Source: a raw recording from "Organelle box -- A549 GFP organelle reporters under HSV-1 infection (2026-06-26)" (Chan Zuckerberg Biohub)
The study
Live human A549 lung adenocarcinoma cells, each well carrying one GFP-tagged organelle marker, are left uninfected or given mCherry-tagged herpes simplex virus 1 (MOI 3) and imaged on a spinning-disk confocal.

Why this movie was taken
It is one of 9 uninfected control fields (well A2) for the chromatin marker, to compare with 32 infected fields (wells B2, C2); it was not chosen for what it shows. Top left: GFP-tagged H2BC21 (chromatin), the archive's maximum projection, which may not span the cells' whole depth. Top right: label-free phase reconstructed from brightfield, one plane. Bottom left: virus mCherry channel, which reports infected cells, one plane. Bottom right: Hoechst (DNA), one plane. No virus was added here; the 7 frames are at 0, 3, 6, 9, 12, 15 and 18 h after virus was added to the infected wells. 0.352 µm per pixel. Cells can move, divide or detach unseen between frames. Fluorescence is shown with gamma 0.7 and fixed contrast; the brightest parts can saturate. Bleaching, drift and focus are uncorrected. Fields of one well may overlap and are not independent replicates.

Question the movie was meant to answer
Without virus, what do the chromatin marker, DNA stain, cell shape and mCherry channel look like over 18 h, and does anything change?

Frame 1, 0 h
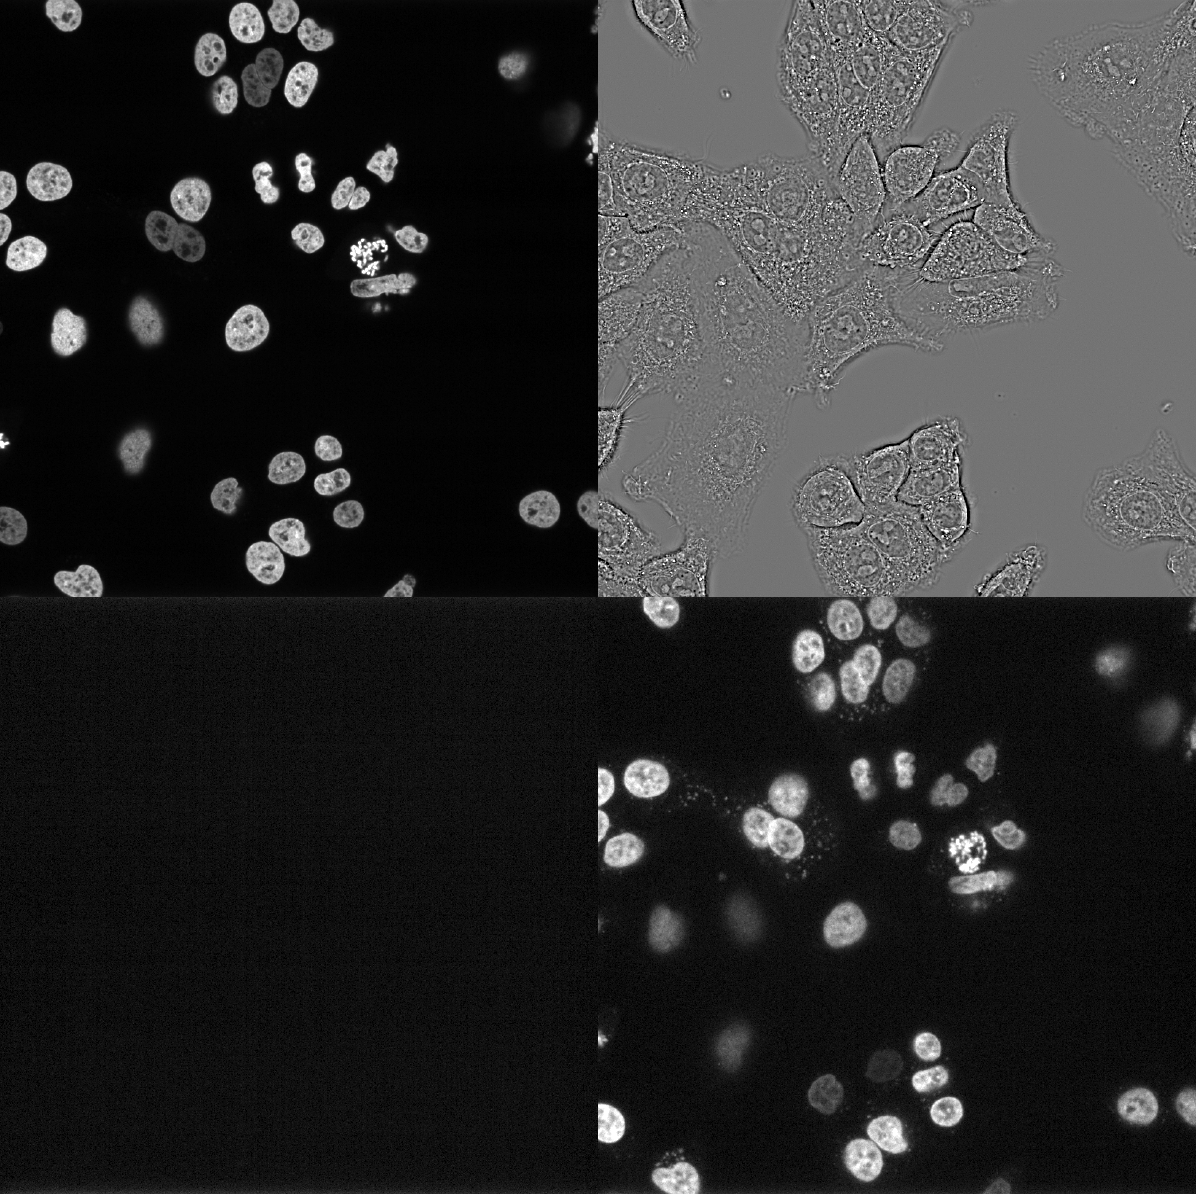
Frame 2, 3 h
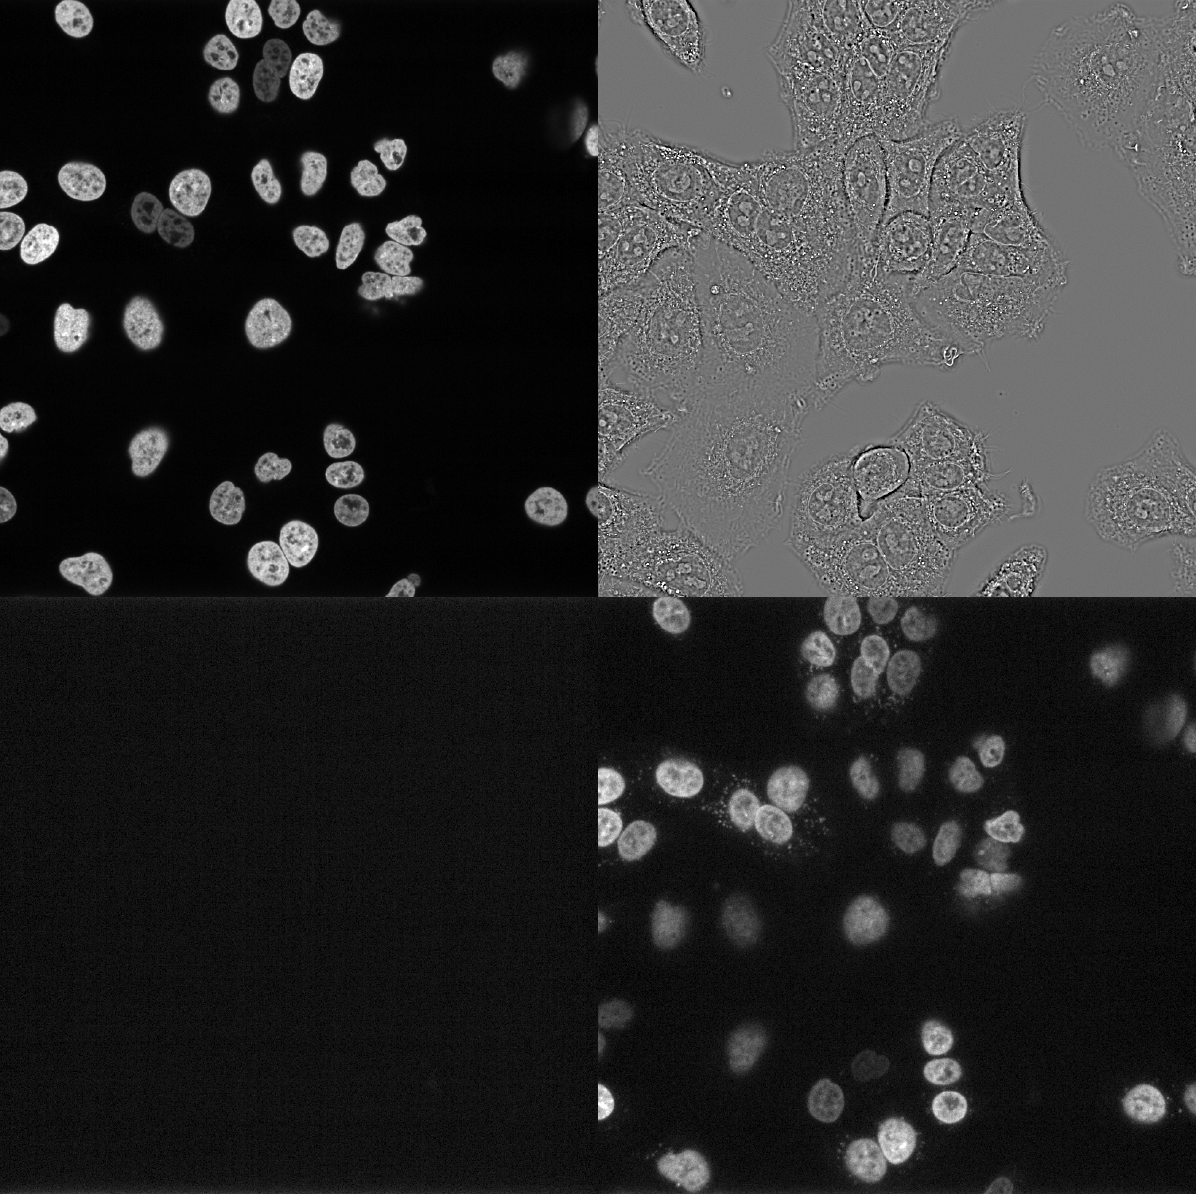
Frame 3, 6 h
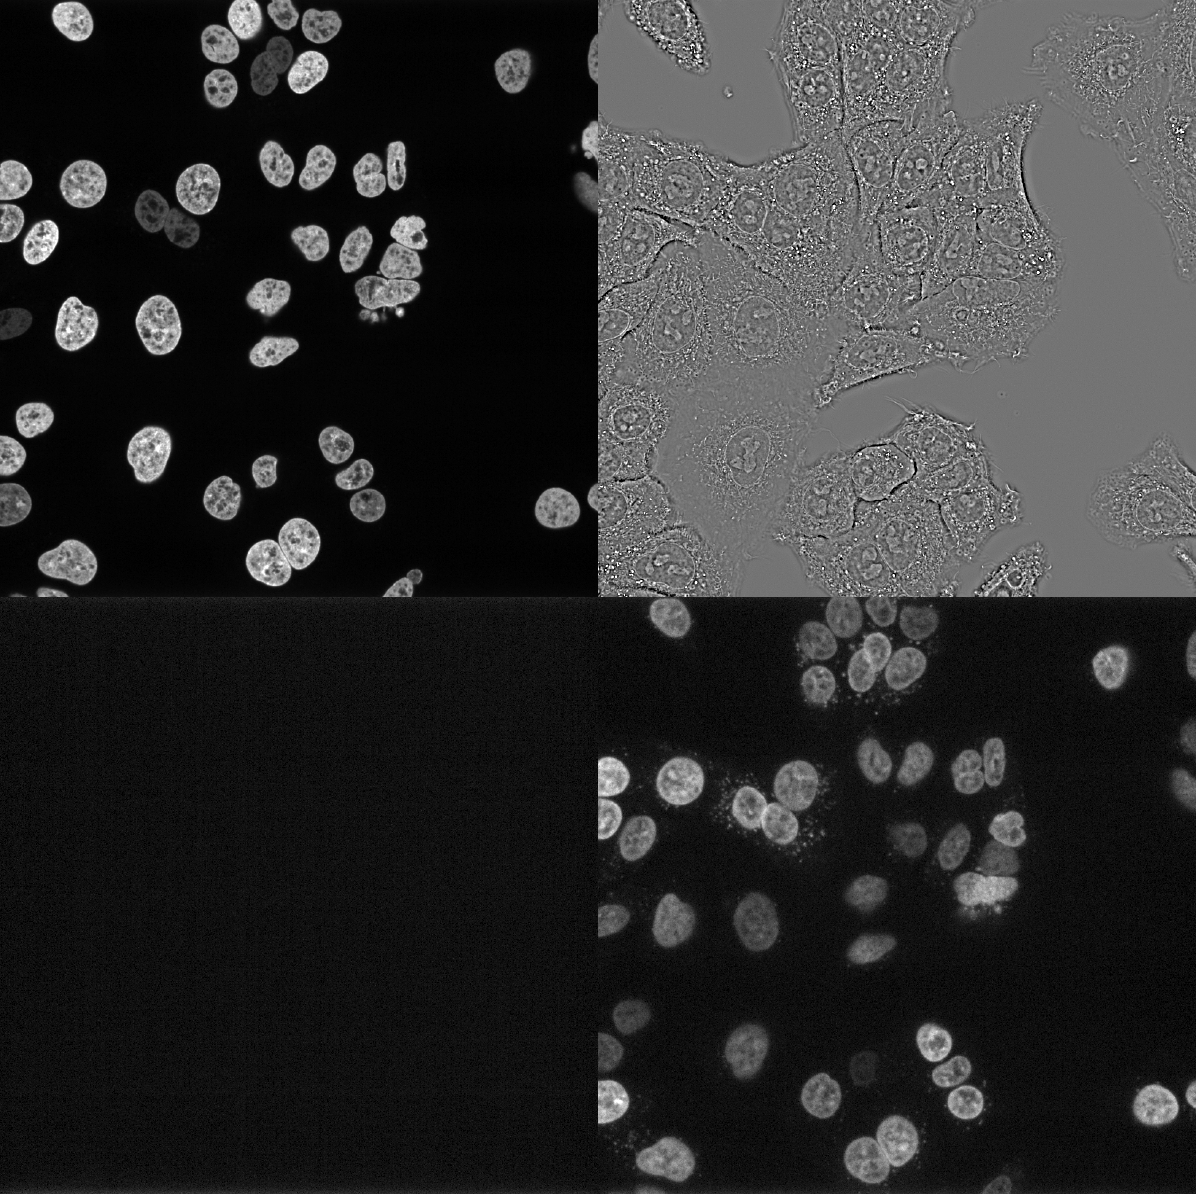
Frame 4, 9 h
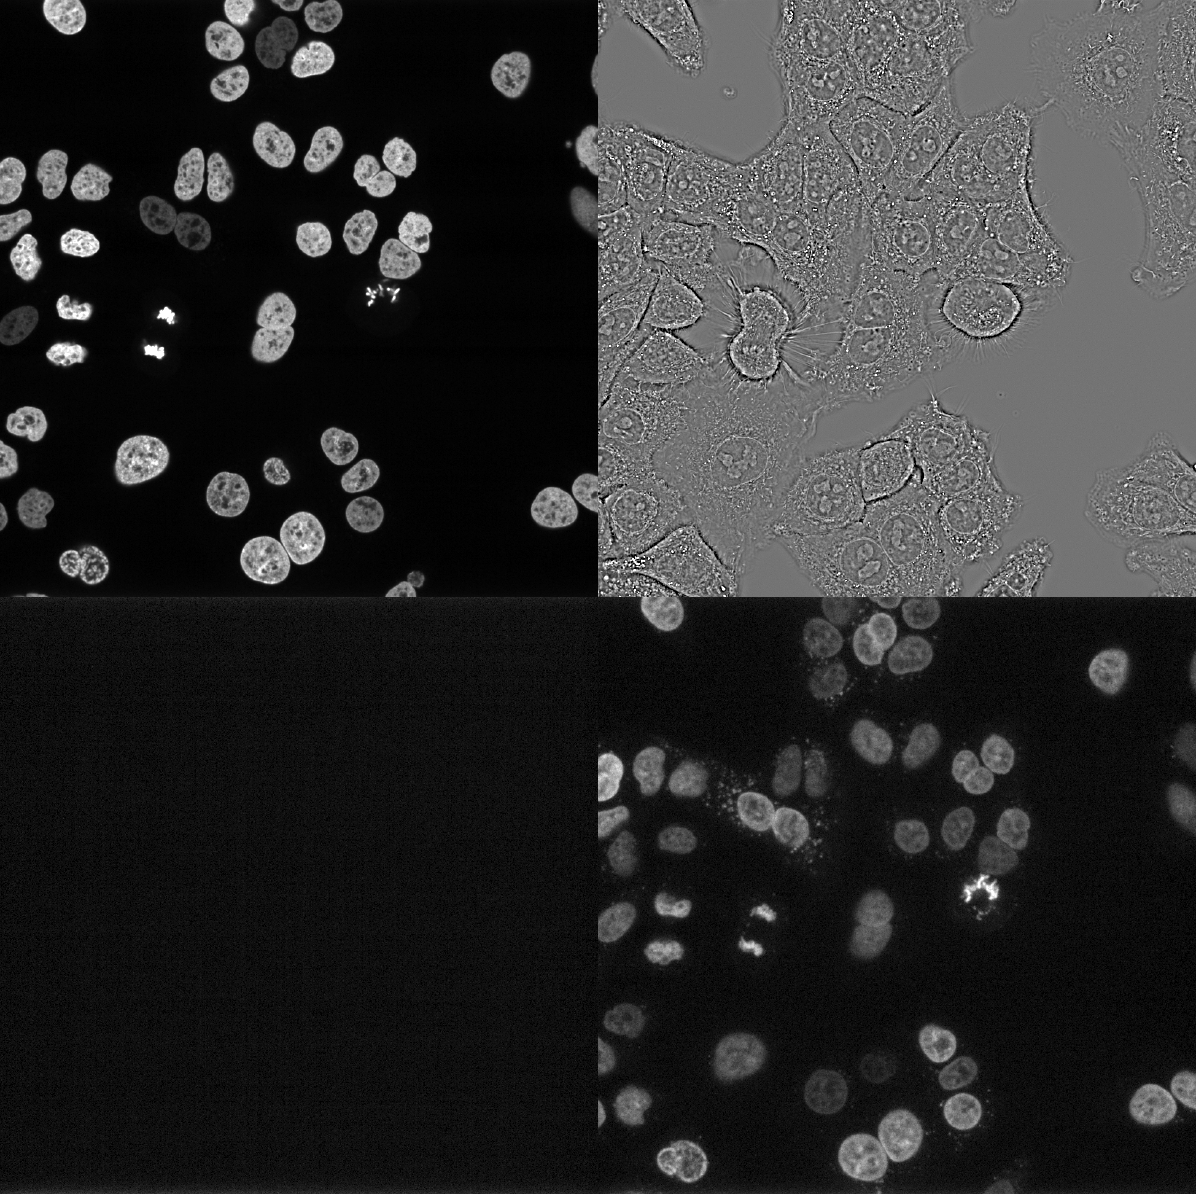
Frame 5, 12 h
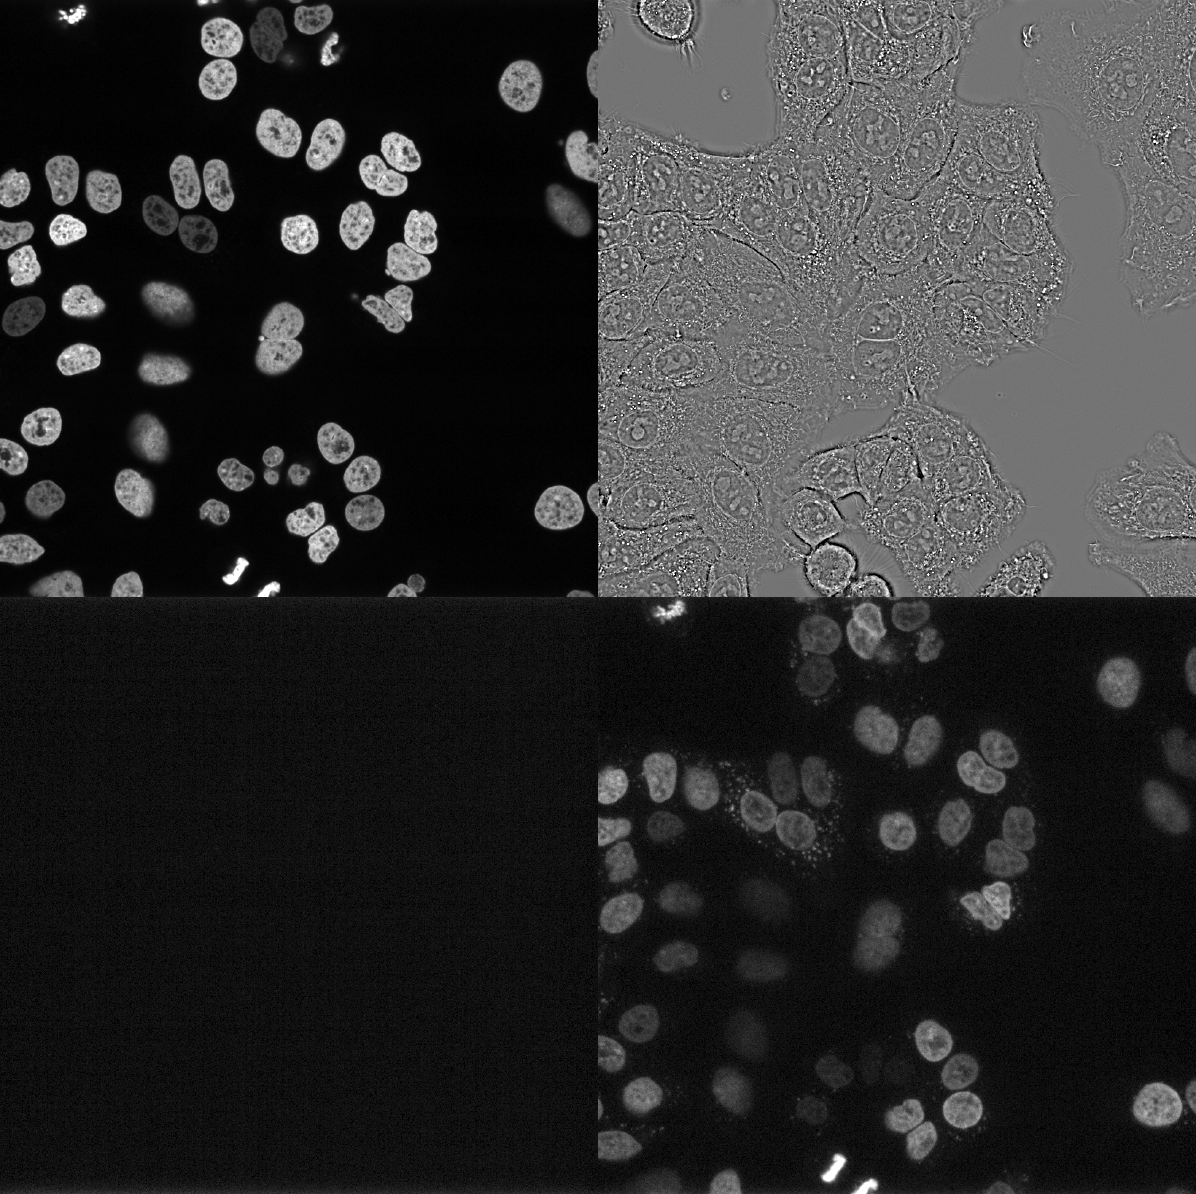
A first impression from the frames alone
A nucleus with satellite chromatin bodies enters mitosis and yields misshapen daughters with a body beside them. Seen: H2B- and Hoechst-positive bodies lie beside this nucleus from 0 to 6 h. At 9 h its chromosomes are condensed and scattered, with outlying pieces. At 12 h there are two angular nuclei pressed together and a small body, and one daughter is still lobed at 15 h. Known: micronuclear chromosomes can missegregate again in the next mitosis. Inference: this may be one cell carrying a micronucleus through division and passing on the defect. The body is not distinct at 15 h, so inheritance is uncertain.

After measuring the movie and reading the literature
Cell with micronuclei divides; one daughter stays lobed
An uninfected lung cancer cell with several small chromatin bodies beside its nucleus divided into two cells with similar amounts of chromatin marker, one of them lobed with a small chromatin speck beside it, but the chromosomes that looked scattered during division are mostly an imaging artefact.

Three limits come first. No test here can identify a body before division with a body after it, show that its chromosomes missegregated, or show that it deformed a daughter. Those need a marked micronucleus, centromere and lamina labels, and frames minutes apart.

Micronuclei are small packets of chromatin outside the main nucleus. The first reader saw bodies beside a notched nucleus in an uninfected A549 cell and proposed that they passed through its division.

The bodies are real. Two are clear at 0 h, they are blurred at 3 h, and four are clear at 6 h, in both GFP and Hoechst. Focus may explain the rise. Phase places them in this cell; one hangs on a stalk, so it may be a nuclear bud.

The most striking frame misleads. At 9 h GFP shows scattered chromosome pieces, but Hoechst shows a prometaphase ring, and GFP falls from 809 to 187 before returning to 666. The GFP projection missed most of the chromatin, probably because the round cell exceeded its depth (inference). A dim Hoechst string below the ring has no GFP and is no brighter than the brightest cytoplasmic puncta in that frame, so it does not show unaligned chromosomes.

The daughters have similar GFP (334 and 315) and ordinary outlines at 12 h. One then becomes lobed (solidity 0.90 at 18 h; sister 0.97). A body lies about 3 µm from it at 12 h, with strong GFP contrast but weak Hoechst; it is not found at 15 h, and a faint one is seen at 18 h. These later gaps could also reflect projection depth.

I compared 11 other divisions in four fields of this well. None left a detectable body, against 2 of 2 body-bearing cells. This favours persistence, but one of the two sits at the detection threshold, the main cell was chosen knowing its outcome, and the other mothers were not systematically traced back. Readable daughters of these divisions were mostly smooth, 0.95-0.98, with a few defocused ones at 0.92-0.94, so the lobing is not typical. Yet the A2_0 daughters largely recovered, and the mother here was already notched. The link to micronuclei is therefore untested.

The record reports none of this. The biology is known: micronuclei mostly persisted through division in HeLa H2B-GFP cells, and marked micronuclear chromosomes missegregated in RPE-1 and PtK1. What remains is one untreated A549 example, useful mainly as a warning that GFP projections here can hide most of a rounded mitotic cell's chromatin.

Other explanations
1) The earlier bodies' chromatin was passed on as the later body (first reader's reading): about 45%. For: 2 of 2 body-bearing divisions versus 0 of 11 others had a body afterwards. Against: one of the two is marginal, the main cell was chosen after its outcome was seen, and no identity is shown. 
2) The earlier bodies were reincorporated or lost and the later ones formed anew: about 35%. For: four bodies before, one or two after; none at 15 h. 
3) Remaining possibilities for the later body, including debris or an extruded fragment: about 20%. Its Hoechst is weak. 
Separate questions: 
4) At least one 6 h body is an interphase bud rather than a mitotic micronucleus: about 50%; it has a stalk. 
5) The bodies belong to a neighbour: below 10%. 
6) The dim Hoechst string at 9 h is unaligned micronuclear chromatin: about 35%; granules or out-of-focus ring fit as well. 
7) Lobing is ordinary variation after division: about 40%, lowered after the added test. In 11 comparison divisions, daughters I could read in focus 3-9 h later were mostly 0.95-0.98; a few defocused ones were 0.92-0.94. Against a strong link: the A2_0 daughters, 0.895 and 0.946 when first seen, recovered to 0.962 and 0.948, and the mother here was already notched, so the shape could be a lineage trait.

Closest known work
Nearest: PMC7502055 (opened, passages). HeLa H2B-GFP cells with micronuclei, including untreated ones, filmed every 10 min for 96 h; most micronuclei persisted through division, a minority reincorporated, and fate was inferred from counts, as here. Differs in cell line, scale and time resolution. 
PMC6051344 (opened, passages): photo-switched micronuclei in RPE-1; in 71% of divisions their chromatids missegregated and stayed as micronuclei, 29% reincorporated. Direct proof, lacking here. 
PMC6505630 (opened, passages): in PtK1, photoactivated micronuclear chromosomes missegregate at the next division. 
PMC3206950 (opened, passages): interphase buds joined by a chromatin stalk, resembling one 6 h body. 
PMC6679434 and PMC10307639: abstracts only. 
Left as new: only an untreated A549 example and the persistent lobing of one daughter, in one cell.

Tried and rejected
An earlier draft said no body followed division in A2_0; a brighter display and a uniform detector found a marginal one at 9 h. It also called lobing probably ordinary; the 11 comparison divisions weaken that. The first small-body detector gave 42 candidates with many nuclear edges and chromosome arms, so no frequency is claimed. Drift estimates disagreed between channels and were unused. Watershed of the touching daughters was wrong and its asymmetry discarded; the hand-drawn split clips a little of the right nucleus at 18 h. The whole-crop segmentation in a check merges the main cell's daughters and was not used for them. Comparison divisions were found by bright mitotic figures and deduplicated by eye, without systematic tracking back to check that every mother lacked bodies. Daughter Hoechst totals were not interpreted: one plane, and fading.

